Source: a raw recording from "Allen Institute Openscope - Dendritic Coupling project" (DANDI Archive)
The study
Mice were habituated to Gabor-patch sequences and natural movies, whose patterns were violated in later sessions. The project asks whether coupling between apical dendrites and cell bodies of pyramidal neurons depends on how well visual input matches predictions.

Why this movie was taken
It is one of many recordings in the collection and was not chosen for what it shows; it may be uneventful. Awake, head-fixed male mouse (Rbp4-Cre;Camk2a-tTA;Ai93, 162 days old), free to run on a wheel; recorded speed is 0 cm/s throughout. Two-photon GCaMP6f in layer 5 neurons of the anteromedial visual area; brightening reports calcium rises with activity. Two planes were recorded simultaneously: left, nominal depth 17 µm, aimed at apical dendrites; right, 300 µm, aimed at cell bodies. A bright cell can ghost at the same spot in the other panel. Gabor sequences ('fixed' block) run throughout: four 0.3 s images then 0.3 s blank, every 1.5 s. Pattern-violating sequences: 7.9–13.6, 28.9–33.1 and 45.4–48.1 s. The clip covers 0–50.11 s in 160 frames, about 0.32 s apart, each averaging 3 raw frames (9.5 Hz), so brief events are blurred. Motion-corrected and denoised by the authors; fixed contrast set separately per panel, gamma 0.7. Spatial scale not recorded; orientation may be rotated or mirrored.

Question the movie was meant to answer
Does activity in either plane change over time, where, and does it bear any relation to the regular or pattern-violating sequences or to activity in the other plane?

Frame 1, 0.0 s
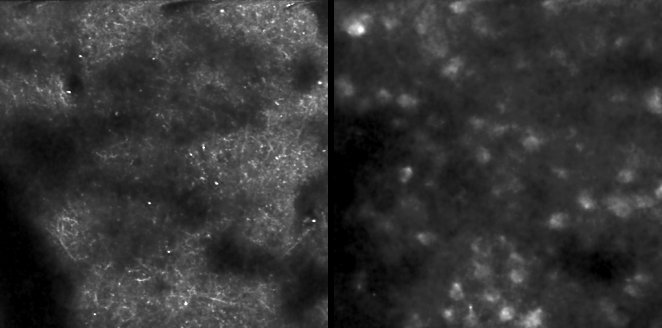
Layer 5 pyramidal neurons span the cortex: their cell bodies lie deep and collect mostly local and feedforward input, while each sends an apical dendrite up to branch into a tuft in layer 1, where feedback from higher areas and thalamus arrives. In other work, tuft input can trigger dendritic calcium spikes that drive bursts at the soma, and back-propagating spikes can carry somatic activity upward. GCaMP6f reports calcium in both compartments, so the experiment can ask whether tuft and soma rise together, and whether violating a learned Gabor sequence changes that coupling.

In the superficial plane, tuft branches form a dense mesh of thin processes and bright puncta, probably branches cut in cross-section or spines, though some may be autofluorescent. Dark gaps are probably blood vessels or their shadows, or places where the curved brain surface leaves the plane. In the deep plane, scattered somata stand out from diffuse neuropil, a few much brighter, including a cluster of moderately bright cells in the close-up.

The mouse is still and regular sequences are running. One frame cannot separate activity from resting calcium or indicator expression, so this is the baseline. Nor can any tuft branch be traced to its soma here.

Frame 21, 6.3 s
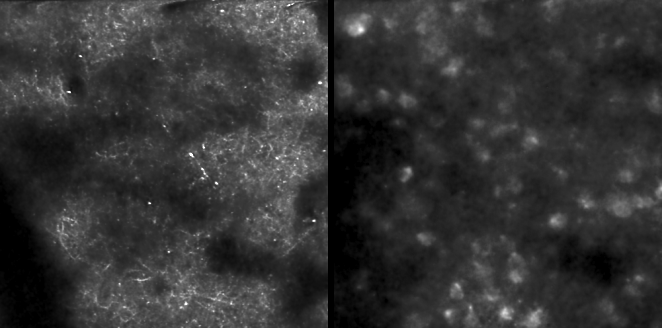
Calcium rises briefly in a few compartments while most of the network stays near baseline, as expected if layer 5 cells fire sparsely in a still mouse watching a familiar sequence. One soma at the end of the row of moderately bright cells flares by 0.9 s and is back near its starting level by 2.2 s, fast enough for GCaMP6f decay after a short burst of spikes, though the spikes themselves cannot be counted. Its neighbours hold steady, so this is that cell's own activity rather than a shift in the whole plane. Another soma at the side edge flares at 2.5 s and has faded by 3.5 s.

From 6.0 to 6.3 s, a line of puncta in the tuft plane brightens together, along with short branches elsewhere. The aligned puncta probably belong to one dendrite weaving through the plane, filled by a dendritic or back-propagating spike. A bright lower-edge soma rises modestly at 6.0 s and settles by 6.3 s, but nothing traces it to these puncta, and their parent cell may lie outside the deep plane. These events precede the first violation, so none needs a surprise signal.

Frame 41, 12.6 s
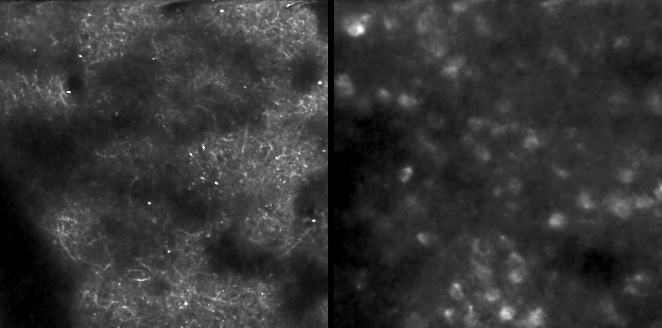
A second layer 5 cell becomes active during the violation: a soma beside the dark, vessel-like gap, close to the cell that flared at 0.9 s, which now stays flat. Calcium in the gap-side soma rises modestly by 8.5 s, falls near baseline by 9.5 s, rises more strongly to a peak at 10.1 s and has mostly decayed by 11.7 s. Two separate peaks suggest two bursts, the second probably containing more spikes. The bright soma in the far corner then flares at 11.3 s and has largely cleared by 12.3 s. All three bursts fall within the violation, which is compatible with surprise but does not show it, because a few sparse bursts also occurred during regular sequences. Most other somata stay near baseline, arguing against a strong population-wide response.

In the tuft plane, the aligned puncta lose most of their calcium signal by 8.5 s, confirming that their rise was transient activity. Near the lower edge, a few short branches brighten from 11.3 to 11.7 s and fade by 12.0 s, alongside the corner soma and far from its position, so ghosting does not explain them. The coincidence fits a back-propagating or dendritic spike, but no branch is traced to that cell. The gap-side soma's strongest peak has no obvious tuft counterpart.

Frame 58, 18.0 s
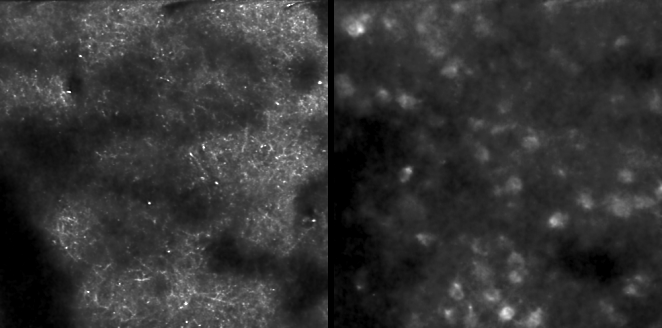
Individual layer 5 neurons keep firing at different times once regular sequences resume. A soma in the lower cluster flares briefly at 15.4 s. The gap-side soma that fired twice during the violation fires twice more, peaking at 16.1 and 17.6 s, so its bursting does not depend on surprise. A brighter cell near the lower edge starts to rise at 16.1 s, saturates the display at 16.4–16.7 s, is already decaying at 17.0 s and is close to baseline by 18.0 s. At 18.0 s a dim mid-field soma is slightly brighter, perhaps starting its own burst. Staggered peaks and quiet neighbours argue against a shared network event or a delayed response to the violation.

In the tuft plane, a few puncta beside a vessel-like gap brighten at 14.5–15.1 s and fade by 16.1 s, probably calcium entry into one dendrite. They precede the somatic peaks, but with no traced connection, that order does not show tuft input driving a soma. A separate short process lights up at 16.4–16.7 s, in the same two frames as the lower-edge soma's peak and at a different position. That is the closest match in timing between planes so far, as expected if spikes fill both compartments, though one coincidence cannot identify the branch.

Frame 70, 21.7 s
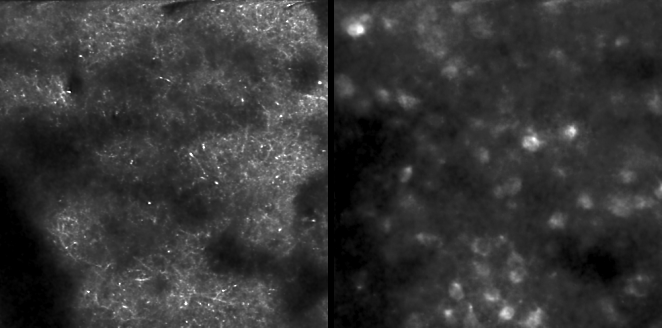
Layer 5 activity now includes a double burst in one soma and then overlapping bursts in two, all during regular sequences. The bright soma in the far corner rises sharply at 19.2 s to a peak at 19.5 s, falls well back by 20.2 s, climbs to a second peak at 20.8 s and is near baseline by 21.7 s. Two separate peaks suggest two bursts rather than continuous firing. The tuft branches that lit up with this cell's flare at 11.3 s stay quiet both times, so they probably belong to another neuron or follow only some of its bursts.

A cluster of tuft branches flares strongly at 18.9 s, one frame before the corner soma, and has largely faded by 19.5 s. Its order would suit tuft input leading a soma, but it could equally come from a cell outside the deep plane.

Two neighbouring somata then flare, the smaller, previously hardly visible one by 21.4 s and the larger by 21.7 s, while nearby cells stay steady. Short branches and puncta scattered across the tuft plane brighten at 21.7 s, away from the somata's positions, so ghosting does not explain them. Back-propagating spikes, dendritic spikes or shared input could produce this; no branch is traced to these cells. No violation is under way.

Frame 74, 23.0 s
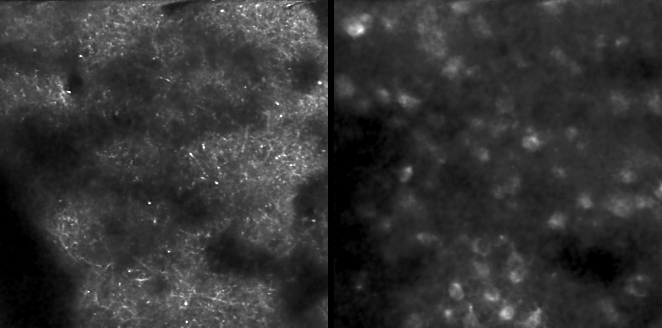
The two neighbouring layer 5 cells go their separate ways. The smaller cell has already lost most of its extra calcium by 22.1 s, just as its larger neighbour reaches its peak. The larger cell probably fired more spikes after 21.7 s; its calcium then falls quickly by 22.4 s and more slowly to near baseline by 23.0 s, while surrounding somata stay steady. Shared input may have started both bursts, but each cell ended its own.

In the tuft plane, a short process at the edge of the field, lit since 21.7 s, is brightest at 22.1 s and back near baseline by 22.4 s. It rises and peaks with the larger soma rather than the smaller one, as expected if the process and that soma belong to one neuron filled by a back-propagating or dendritic spike. A single shared event could still be coincidence between unrelated cells. Other branches active at 21.7 s also fade. Regular sequences are still running, so none of this needs a violation.

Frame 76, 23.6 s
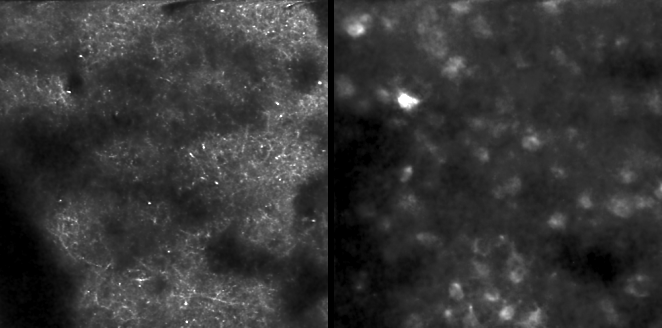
A single layer 5 neuron, near the dark edge of the deep plane, starts a strong burst while the other somata stay quiet. Its soma is near baseline at 23.0 s, climbs steeply by 23.3 s and is brighter still, close to display saturation, at 23.6 s. In other work GCaMP6f rises within about a tenth of a second of a spike, so a climb across two successive frames suggests that spiking continued and calcium kept accumulating, although frame averaging blurs the onset and the number of spikes cannot be read. The dimmer cell right beside it stays flat, so the drive is specific to this neuron or only it crossed threshold.

In the tuft plane, a short row of puncta in the opposite upper corner brightens over the same two frames, beginning at 23.3 s. It is far from the soma's position, so ghosting does not explain it; a back-propagating or dendritic spike in this cell's tuft would, but the branch is not traced and chance remains possible. Regular sequences continue, and no violation is needed to trigger the burst.

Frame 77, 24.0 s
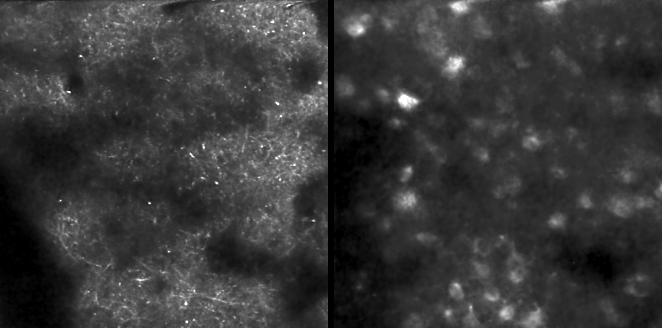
Several layer 5 neurons now become active within the same third of a second, so the network shifts from one bursting cell to a scattered group. By 24.0 s, calcium rises in a soma on either side of the earlier burster, in two cells at the upper edge of the deep plane, and weakly in a small profile just below the burster, either a soma or a dendrite in cross-section. The burster itself is already dimming, so its spiking has probably slowed or stopped as the others begin. Many cells, including the lower cluster, change little, which argues against a focus shift. Shared visual or recurrent input could recruit this subset, but frame averaging hides the firing order, and chance overlap remains possible.

The diffuse signal between cells has also been rising since 23.3 s, clearly in the deep plane and slightly in the tuft plane, so a broader rise in neuropil activity probably accompanies the somatic bursts, although light leaking between planes could contribute. In the tuft plane, several puncta in one upper corner brighten at 24.0 s beside the row already active; none sits at the position of an active soma, so ghosting is unlikely. Regular sequences continue, so even a multi-cell response does not require a violation.

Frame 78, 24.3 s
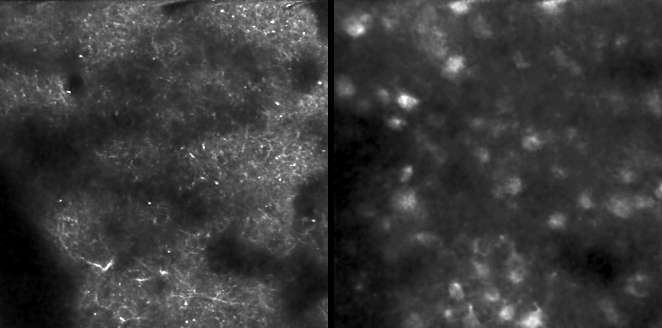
A stretch of apical dendrite now takes on a strong calcium load. In the tuft plane, a bent process near the dark lower edge, faint at 24.0 s, lights up along both arms by 24.3 s, and a few short branches and puncta nearby brighten in step with it, perhaps as parts of one tuft. Calcium rising along the whole visible stretch suggests a dendritic spike or a back-propagating burst rather than input to one spine, though frame averaging hides any spread. No soma lights up at the matching position, so ghosting is unlikely.

In the deep plane, activity passes to different cells. The earlier burster keeps losing calcium and the soma above it dims slightly, while the small profile below rises further. A previously faint soma in mid-field and one at the lower edge also begin to brighten, in the same frame as the bent process. The tuft rise therefore follows the first somatic group by a frame but coincides with these two, so its order relative to a parent soma cannot be settled; no branch is traced to any of them, and chance overlap remains possible. Regular sequences are still running.

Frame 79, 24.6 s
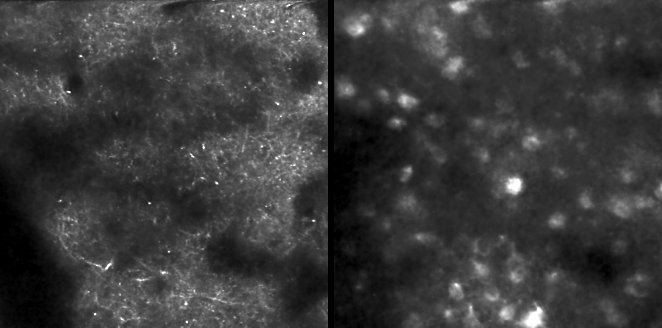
A single mid-field layer 5 soma fires what is probably a strong burst, while part of the scattered group that preceded it falls quiet. Its calcium goes from modest at 24.3 s to among the brightest in the deep plane by 24.6 s, and the dimmer cell body touching it stays near baseline. Such a steep rise suggests several closely spaced spikes, although their number cannot be read. A larger soma near the dark edge loses most of its calcium and the earlier burster keeps fading, while the lower-edge soma and one upper cell brighten further. The diffuse signal between cells peaks now, about a fifth above its 23.0 s level in the deep plane and slightly raised in the tuft plane, so these individual bursts ride on a brief network-wide rise, probably in neuropil.

In the tuft plane, the bent dendrite dims but remains visible, so its main calcium entry has probably ended. It was brightest at 24.3 s, when this soma was only starting to rise, so the two could be linked only through the burst's first spikes. A different short branch, near the upper edge, brightens in the same frame as the soma's steep rise and at a different position, which makes it another candidate for that cell's tuft, though untraced. Regular sequences continue.

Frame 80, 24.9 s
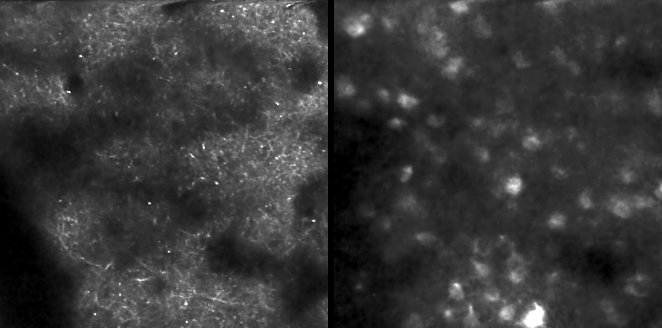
The mid-field layer 5 neuron stops firing, or slows sharply, while the soma at the lower edge keeps accumulating calcium. The mid-field cell is clearly dimmer by 24.9 s but still well above its level before the burst, as expected if spiking was brief and GCaMP6f is now decaying. The lower-edge soma has risen over three successive frames and is now the brightest cell, so its spiking probably lasted much longer, perhaps as repeated bursts. Most cells between and around them change little, though the small profile below the earlier burster dims, so each neuron still follows its own course.

In the tuft plane, the bent dendrite has lost most of its calcium signal, leaving only a faint trace, which confirms a transient event lasting under a second. It falls while the lower-edge soma rises, so if the two belong to one cell, their calcium diverges here; no traced branch shows that they do. Regular sequences continue.

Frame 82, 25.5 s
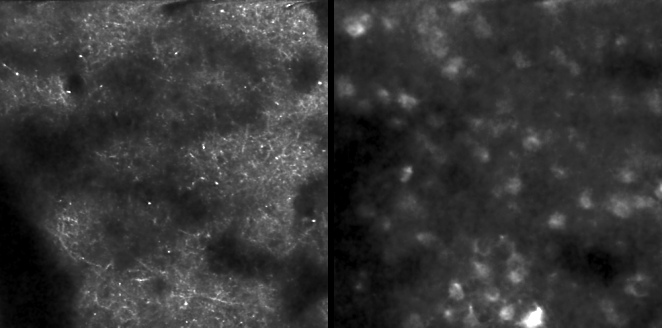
The active group of layer 5 neurons is winding down, each cell clearing calcium as its spiking stops. The mid-field soma loses much of its extra calcium by 25.2 s and is close to its pre-burst level by 25.5 s, a fast and then slower decline with no second rise. That fits a short burst followed by calcium buffering and extrusion, as seen through GCaMP6f. The earlier burster, the small profile below it and an upper-edge soma also fade, and the diffuse signal between cells falls back in both planes, while the lower cluster changes little. The lower-edge soma stays the brightest cell, its bright area shrinking slightly by 25.5 s; it has probably passed its peak, although display saturation hides its exact course.

In the tuft plane, a short line of puncta near the side edge has brightened step by step since 24.6 s and is clear by 25.5 s. The other tuft events here jumped within a frame or two, so this slower climb could be calcium building up in one dendrite, or that dendrite drifting gradually into focus. No soma rises with it. Regular sequences continue.

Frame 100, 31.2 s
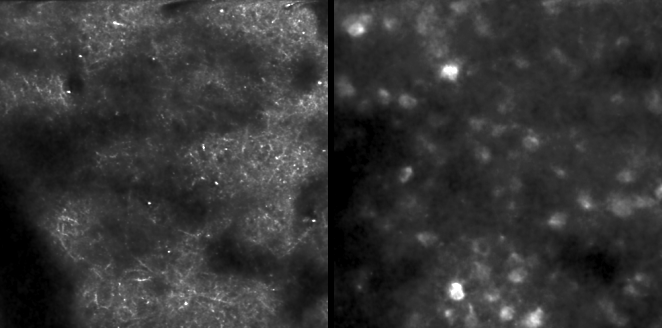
Layer 5 firing remains sparse and mostly staggered as the second violation begins. Before it, the lower-edge soma sheds much of its calcium, confirming that it had passed its peak, while an upper soma flares at 26.8 s, peaks at 27.1 s and is mostly recovered by 28.4 s. In the first frame of the violation, 29.0 s, the row-end soma that flared at 0.9 s brightens, as does a mid-field cell near the dark edge; the second peaks at 29.3 s and is near baseline by 30.3 s. At 31.2 s, one upper soma and one in the lower cluster are both bright, probably from bursts, while most neighbours stay steady. Shared input, perhaps including a mismatch signal, could recruit them, but similar flares during regular sequences make chance overlap plausible.

In the tuft plane, the line of puncta near the side edge stays bright to about 28 s and then fades, longer than any single transient so far. A small patch of dendrite is active at 29.0–29.3 s, with the cell near the dark edge, and a separate short process at 31.2 s. Each coincides with somatic activity at a different position, so ghosting is unlikely; that fits dendritic or back-propagating spikes, but does not establish coupling.

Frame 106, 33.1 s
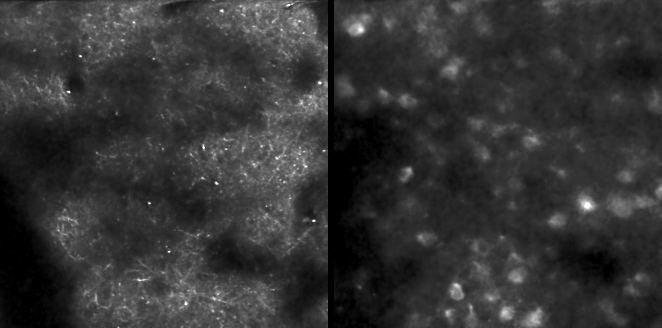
Two touching layer 5 cells are active one after the other during the violation, and a third fires as it ends. The upper soma stays very bright through 31.5 s, when calcium begins rising in the profile pressed against it. That neighbour peaks at 31.8 s as the first cell declines, and both then fade, quickly at first and more slowly toward 33.1 s. The same neighbour flared at 24.0 s while the first cell was quiet, so these are two separate neurons, or a neuron and another cell's thick dendrite, recruited in turn, perhaps by shared or recurrent input. The lower-cluster soma also decays from 31.2 s, so its burst had probably already ended.

By 33.1 s, the row-end soma across mid-field brightens sharply within one frame, probably starting a burst. This cell also fired in the violation's first frame, but it fired during regular sequences at 0.9 s too, so its timing cannot separate mismatch from ordinary sparse firing.

In the tuft plane, the short process active at 31.2 s has faded by 31.5 s. Only a few faint puncta brighten at 31.8 s, too little to indicate a dendrite-wide event matching the later somatic bursts.

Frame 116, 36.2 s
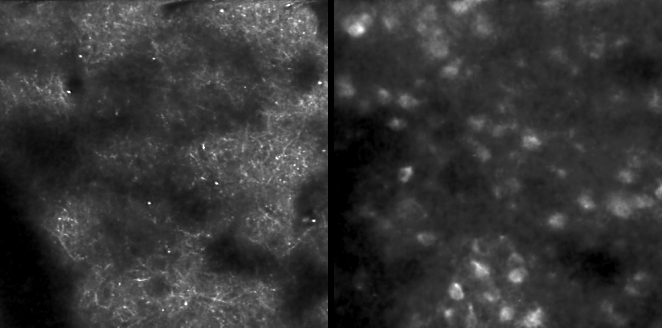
The layer 5 network falls quiet after the violation ends, then a scattered set of cells becomes active together during regular sequences. The mid-field soma that flared at 33.1 s loses most of its extra calcium by 33.7 s and is near baseline by 34.0 s, so its burst was probably brief. Few somata change clearly from then until 35.6 s, which argues against a strong sustained after-effect of the violation.

By 36.2 s, a soma in the lower cluster brightens sharply, joined by a small cell near the dark edge and, more weakly, several somata toward the upper edge. Adjacent lower-cluster cells hold steady, so spiking in selected neurons is the likeliest cause, although a slight focus shift could add to the faint upper-edge rises. Shared or recurrent input might recruit this group about three seconds after the violation.

In the tuft plane, one punctum near the dark margin brightens at 36.2 s, too small a signal to indicate a dendrite-wide event matching the somatic group.

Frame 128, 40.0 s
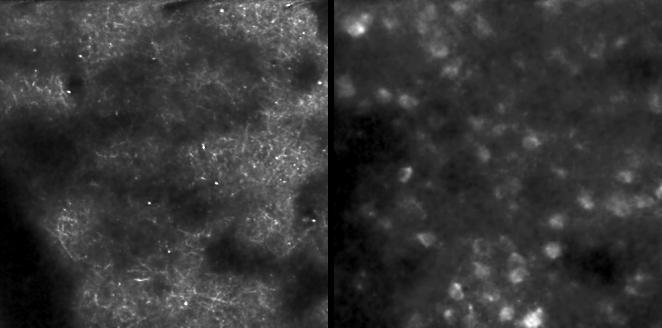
A lower-edge layer 5 soma, probably the cell that fired for so long near 25 s, goes through another prolonged response while other cells fire briefly around it. Its calcium climbs through 36.9 s to display saturation by 37.5 s, stays high until about 39.4 s and falls clearly by 40.0 s. Repeated spiking probably kept it loaded, making this a recurring habit of one neuron, with no violation under way.

The lower-cluster soma from 36.2 s dips slightly and then rises to a higher peak at 37.2 s before decaying by 37.8 s, so it probably fired a second burst. An upper soma peaks at 36.9 s, fades by 37.5 s and flares again at 38.4 s, and a cell at the dark margin is active at 37.5–38.1 s. By 40.0 s a soma beside the vessel-like gap flares from near invisibility, so its burst has just begun.

In the tuft plane, a short process rises at 37.5 s, peaks at 37.8 s and fades by 38.1 s, the same course as the dark-margin cell and at a different position, so the two may be one neuron's tuft and soma. Puncta beside a vessel-like gap are active at 39.4–39.7 s, the same group as at 14.8 s, with no matching soma. No tuft signal is as sustained as the lower-edge soma's, but its tuft may lie outside the plane, so uncoupling cannot be inferred.

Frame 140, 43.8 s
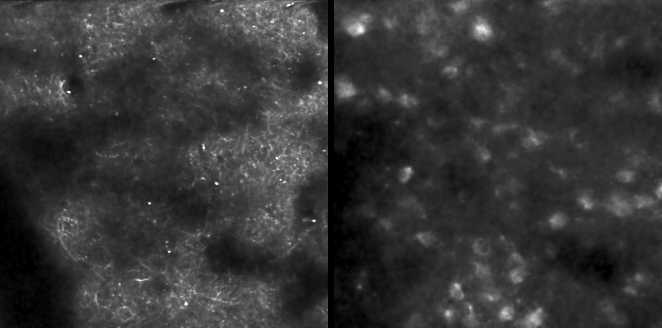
The layer 5 network passes through a lull of about two seconds, then two separated cells become active together during regular sequences, before the third violation. The soma beside the vessel-like gap loses nearly all its extra calcium by 40.7 s, so the burst seen at 40.0 s was brief. The lower-edge soma dims gradually through 43.8 s, as expected if its long spiking has slowed or stopped and calcium is being cleared. Other somata change little from 41.3 to 43.2 s.

An upper soma, faint at 43.2 s, begins to rise by 43.5 s and flares strongly by 43.8 s, when a cell at the side edge brightens more modestly. The cells between them hold steady, which favours selective spiking over a focus shift.

In the tuft plane, a short process is active at 40.7 s and gone by 41.3 s. At 43.8 s, several short branches near a vessel-like gap brighten together, starting in the same frame as the side-edge cell but at different positions, so ghosting is unlikely. Dendritic or back-propagating spikes could explain this coincidence, yet no branch is traced to either cell.

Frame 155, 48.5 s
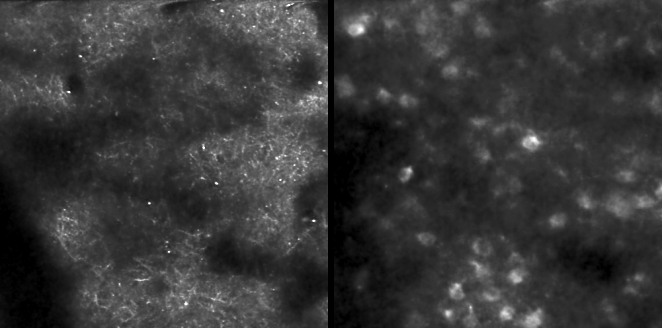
The clearest joint tuft and somatic event comes just before the third violation. The side-edge soma, only modestly bright at 43.8 s, jumps to display saturation at 44.1 s, and three tuft branches around the vessel-like gap peak in the same frame. The branches are near baseline by 44.8 s and the soma, decaying more slowly, by about 45.7 s. The upper soma had already peaked at 43.8 s, so the branches follow the side-edge cell. No ghost appears at its matching position, so one neuron's soma and tuft, filled together by spikes, is a good explanation, though the branches are not traced.

During the violation, cells fire in turn. A small lower-edge soma flares at 46.0 s and is near baseline by 47.0 s; a streak along the upper rim of a mid-field soma also brightens then, probably a neighbouring cell or a crossing dendrite. A lower-cluster cell flares at 47.3–47.6 s and fades by 47.9 s. The ring-shaped mid-field soma itself, the larger of the pair from 21.7 s, its nucleus darker where GCaMP6f is excluded, lights up strongly at 48.5 s, in the second frame after the violation ends; several lower-cluster cells rise weakly with it. The short tuft process at the edge of the field, last lit with this soma, brightens again in that frame. A lower branch is active at 46.6–47.0 s without a clear somatic flare. No plane-wide response marks the violation.

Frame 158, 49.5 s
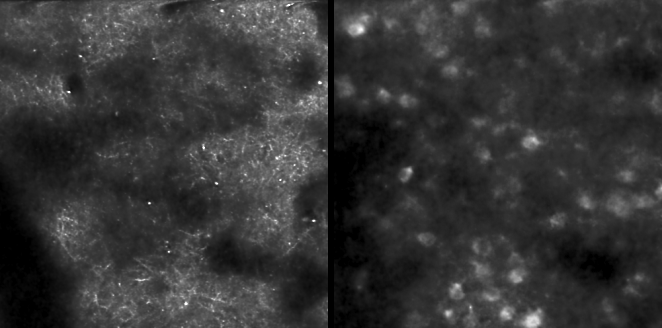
Two well-separated layer 5 cells reach their peak together just after the third violation, then start clearing calcium at once. The ring-shaped mid-field soma rises to display saturation by 48.8 s, so its main calcium load arrives after the violation and the level at 48.5 s was only the early part of the burst. The lower-edge soma, probably the cell with the earlier prolonged responses, reaches saturation in the same frame, and a few lower-cluster cells peak more weakly. Both bright cells dim by 49.2 s; by 49.5 s the mid-field cell's ring shape is visible again, while the lower-edge cell keeps more signal. This fits brief bursts, much shorter than the lower-edge cell's earlier firing. Most intervening cells change little, arguing against a focus shift. Shared input, possibly a delayed mismatch response, could recruit the group, but similar pairings occurred during regular sequences.

In the tuft plane, the short process at the edge of the field peaks at 48.8 s with the mid-field soma and is back to baseline by 49.2 s, sooner than the soma. The same process lit up with the same soma at 21.7–22.1 s and showed no comparable rise in between, and its position differs from the soma's, so ghosting is excluded. They are probably one neuron's tuft and soma rising together, once during regular sequences and once just after a violation, though shared input to two cells remains possible.

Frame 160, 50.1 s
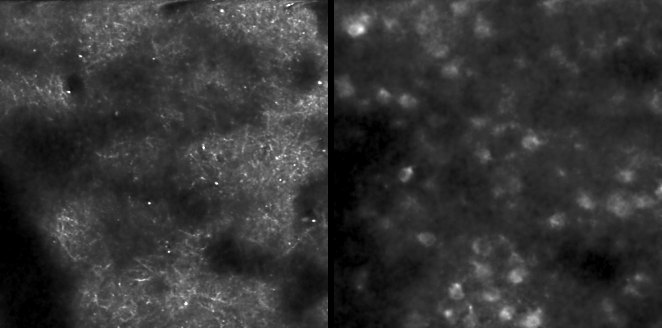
The two layer 5 cells that peaked together keep clearing calcium, and no new burst begins before the recording ends. The mid-field soma dims through 49.8 s and by 50.1 s is only modestly brighter than its neighbours, its ring shape still visible. The lower-edge soma also loses signal but stays among the brighter cells. Neither rises again, so their spiking has probably stopped or slowed sharply, leaving buffering and extrusion, along with GCaMP6f's own slow unbinding, to set the decay. Surrounding somata hold steady, and the tuft plane shows no clear change.

Over the whole clip, both planes show sparse, mostly staggered transients during regular and violating sequences alike, over a diffuse signal that drifts up and down in the two planes together, highest near 24.6 s during regular sequences. No consistent population response follows the three violations. Several tuft branches rise in the same frames as particular somata, and one pair does so twice, which points to coupling in those cells. Without traced branches, and with so few violations, whether a mismatch changes that coupling cannot be judged here.

